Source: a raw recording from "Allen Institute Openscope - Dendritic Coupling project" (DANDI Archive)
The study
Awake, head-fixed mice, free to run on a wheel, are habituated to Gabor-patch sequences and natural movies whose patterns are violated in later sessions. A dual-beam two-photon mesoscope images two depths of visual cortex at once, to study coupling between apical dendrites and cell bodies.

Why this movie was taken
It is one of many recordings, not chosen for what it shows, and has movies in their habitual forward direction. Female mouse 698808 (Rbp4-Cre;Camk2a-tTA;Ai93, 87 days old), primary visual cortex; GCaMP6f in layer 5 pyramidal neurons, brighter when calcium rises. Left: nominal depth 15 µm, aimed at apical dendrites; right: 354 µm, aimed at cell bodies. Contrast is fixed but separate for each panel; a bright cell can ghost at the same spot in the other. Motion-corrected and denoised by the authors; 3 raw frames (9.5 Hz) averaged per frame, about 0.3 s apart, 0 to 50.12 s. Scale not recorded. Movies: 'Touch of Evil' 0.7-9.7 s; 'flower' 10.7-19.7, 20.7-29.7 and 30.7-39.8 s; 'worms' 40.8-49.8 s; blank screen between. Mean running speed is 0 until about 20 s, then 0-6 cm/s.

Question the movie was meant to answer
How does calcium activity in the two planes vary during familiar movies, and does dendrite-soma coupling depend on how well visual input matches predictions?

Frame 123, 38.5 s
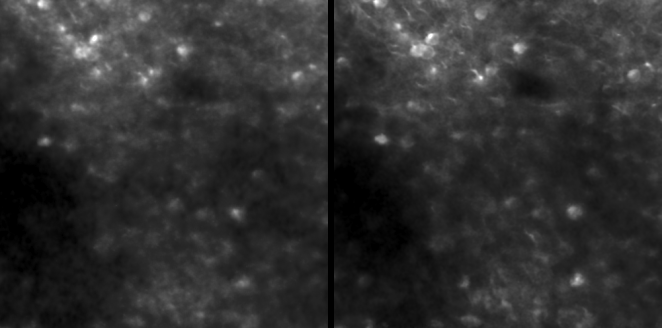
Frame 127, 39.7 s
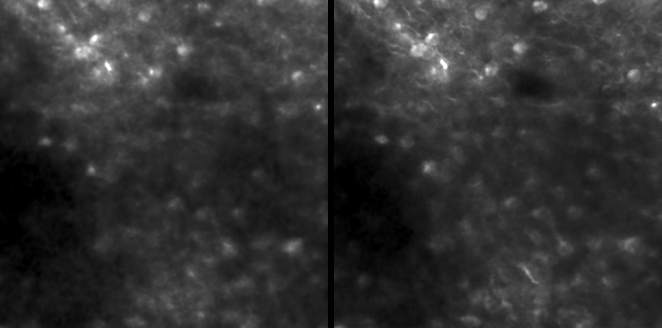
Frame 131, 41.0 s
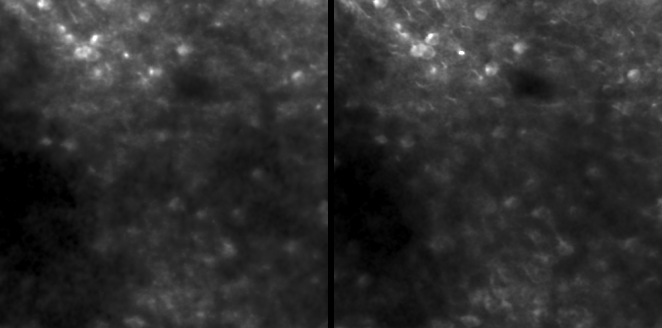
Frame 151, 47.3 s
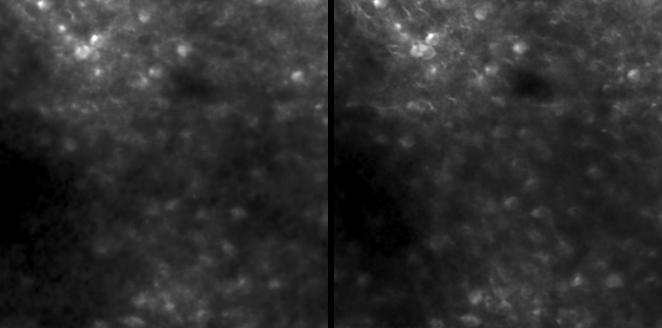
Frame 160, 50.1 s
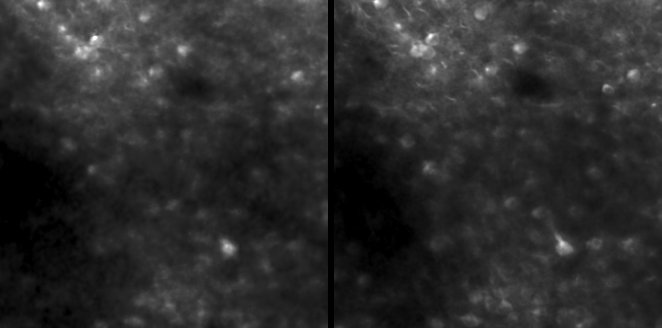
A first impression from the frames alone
A dispersed set of cells active at the end of the third flower reappears, more weakly, at the end of worms. The notes single out three lower-field neurons, but the recurring group looks larger. Around 39.7-40.0 s the dark-patch soma, tapering neuron, margin soma and a short process below the cluster are all bright. At 50.1 s the tapering neuron is again strong, the margin soma is clear, and the dark-patch soma and short process look modestly raised. The dark-patch soma, margin soma and tapering neuron are also bright at 19.9 s, the first flower's end. The group is scattered across the field and recurs across two film contents, so one local source or one image feature is an unlikely cause. At 40.0 s the rise began just before offset. Possible causes are anticipation of a learned 9 s clip length, arousal at trial boundaries, or a slow rhythm close to the 10 s trial spacing. The second flower's end did not bring back the same set. The summary also reports no end-of-film rise in a later session, so chance remains likely.

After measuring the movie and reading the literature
Recurring cells belong to a longer repeated sequence
Some visual-cortex cells that lit up as one film ended did so again as the next ended, but they were the tail of a four-to-five-second sequence in which 23 of 54 active spots fired again ten seconds later, mostly in the same order, under a film labelled as different.

The reader saw scattered deep-plane cells glow at the end of the third flower film and again, more weakly, at the end of worms. Four of the six named items do so. The dark-patch soma and short process do not: at 50.1 s they reach 4% and 8% of their peaks. All five regions active at the worms end had been active at the third flower's end, but 16 of that earlier set of 21 were not seen again; the clip stops 0.3 s after the film, so some may be missed.

The meaning given to it is not supported. These cells are the tail of something longer. From about 35.5 s, 54 regions fire; 23 fire again about 10.1 s later, where 12 were expected, and 19 of the 23 keep their timing within 0.6 s. Before the end cells fire, 13 of 16 already do so (p=0.006). A clip-end signal, whether anticipation or arousal at the boundary, is therefore not needed. Nor do film ends raise activity in any of three other film movies, one of them too sparse to be informative.

The cause is untested. Natural films ordinarily evoke sparse, well-timed episodes in V1 (PMC8397750), so the usual reason for such a repeat is the same pictures. In this mouse's later session four of four same-label pairs match (0.17-0.22) and six of six different-label pairs do not. Here flower and worms match (0.24) while three of three flower pairs barely do (0.06 or less). My leading inference, at about one in three, is that labels or timing attached to this clip are wrong. Several measurements oppose it: no label shift explains all pairs, the first halves of the trials do not match, no later-session film template matched, and another mouse's recording follows its labels poorly. A repeated behavioural state is the main rival; running correlates weakly, while pupil and eye position were unavailable. A film-offset response may add to a few cells. A true trial-timed sequence is possible, at about one in ten, from one pair of passes.

Could processing have made it? Averaging three raw frames blurs timing by 0.3 s, and temporal denoising acts over seconds (general knowledge), so neither should copy activity 10 s away. Residual sideways shift was at most 0.3 px and no frames are duplicated; axial movement was not measured. Taking a 50 s excerpt matters more: it allowed one pair of passes and cut off the last blank. The left plane shows what crosstalk would give. No source paper was found.

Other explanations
1. Correct labels, with a state- or behaviour-locked sequence (running, pupil, eye movement) recurring 10 s later: 0.27. For: the mouse runs again in the 37.5-40 s bin and during 47.5-50 s. Against: running differs (0 to 3 cm/s, then steady 6), and correlates weakly with the named traces (-0.04 to 0.32) and with the population (0.29) over 20 bins. Running is coarse; pupil and eye untested.
2. Correct labels, with elapsed-time coding or anticipation of clip end: 0.12. For: the lag equals the trial period within a frame. Against: absent in the second flower and in 6 of 6 different-film pairs of other6; begins about 4 s before the end.
3. Plain film-offset response: 0.13 as main cause. For: several cells rise in the frame starting about 39.7 s; 5 of 5 worms-end regions were third-end regions. Against: fails at the second flower's end, no end excess in 0 of 3 other movies, and the repeat holds before the end. May contribute to those five regions.
4. Coincidence, including the post-hoc choice of window: 0.1. Against: permutation tests and best of all window pairs. For: one pair of passes only, and the test of pre-end timing is more modest (p=0.006).
5. Imaging artefact: 0.03 (see report).

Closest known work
Nearest: PMC8397750 (opened, passages): V1 excitatory cells respond to repeated natural movies in sparse, precisely timed episodes with variable gain. Same: sparse timed activity recurring with different gain. Differs: the clip was known to repeat, and was followed over weeks. Left as new only if the labels here are right: recurrence under a different film.
PMC8376248 (opened, passages): layer 2/3 ensembles and about 1 s sequences recur in spontaneous and evoked activity. Differs: layer and duration.
PMC10192216 (opened, passages): text describes mean dF/F transients at stimulus onset and offset in this mouse line (Fig. 9 caption; not viewed). Differs: Gabor/flow stimuli, averages.
PMC10849505 (opened, passages): elevated V1 layer 2/3 activity at an expected, omitted element. Differs: trained 250 ms elements.
PMC13496207 (opened, passages): interval-related ramping in visual cortex argued not to be prediction.
PMC10860604 (opened by keyword): pattern violations, same programme.
PMC6974354 (abstract only): layer 5 dendrite-soma coupling.

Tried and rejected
Single local source: rejected; the repeat holds in all four half-field splits.
General end-of-film rise: marginal here (p=0.037), 0 of 3 other movies.
Same film content across flower trials: 3 of 3 pairs 0.06 or below.
Simple label shifts: +10 s scores 0.07 against 0.00 at zero; larger shifts rest on few pairs.
First-flower match to a later 'Touch of Evil' trial: dropped; three cells carried 60% of it, and similar scores arose elsewhere and with misplaced regions.
Left panel as dendritic confirmation: rejected as probable crosstalk.
Duplicate fragments of one cell: stricter merging changes 170 to 164 regions and leaves the result.

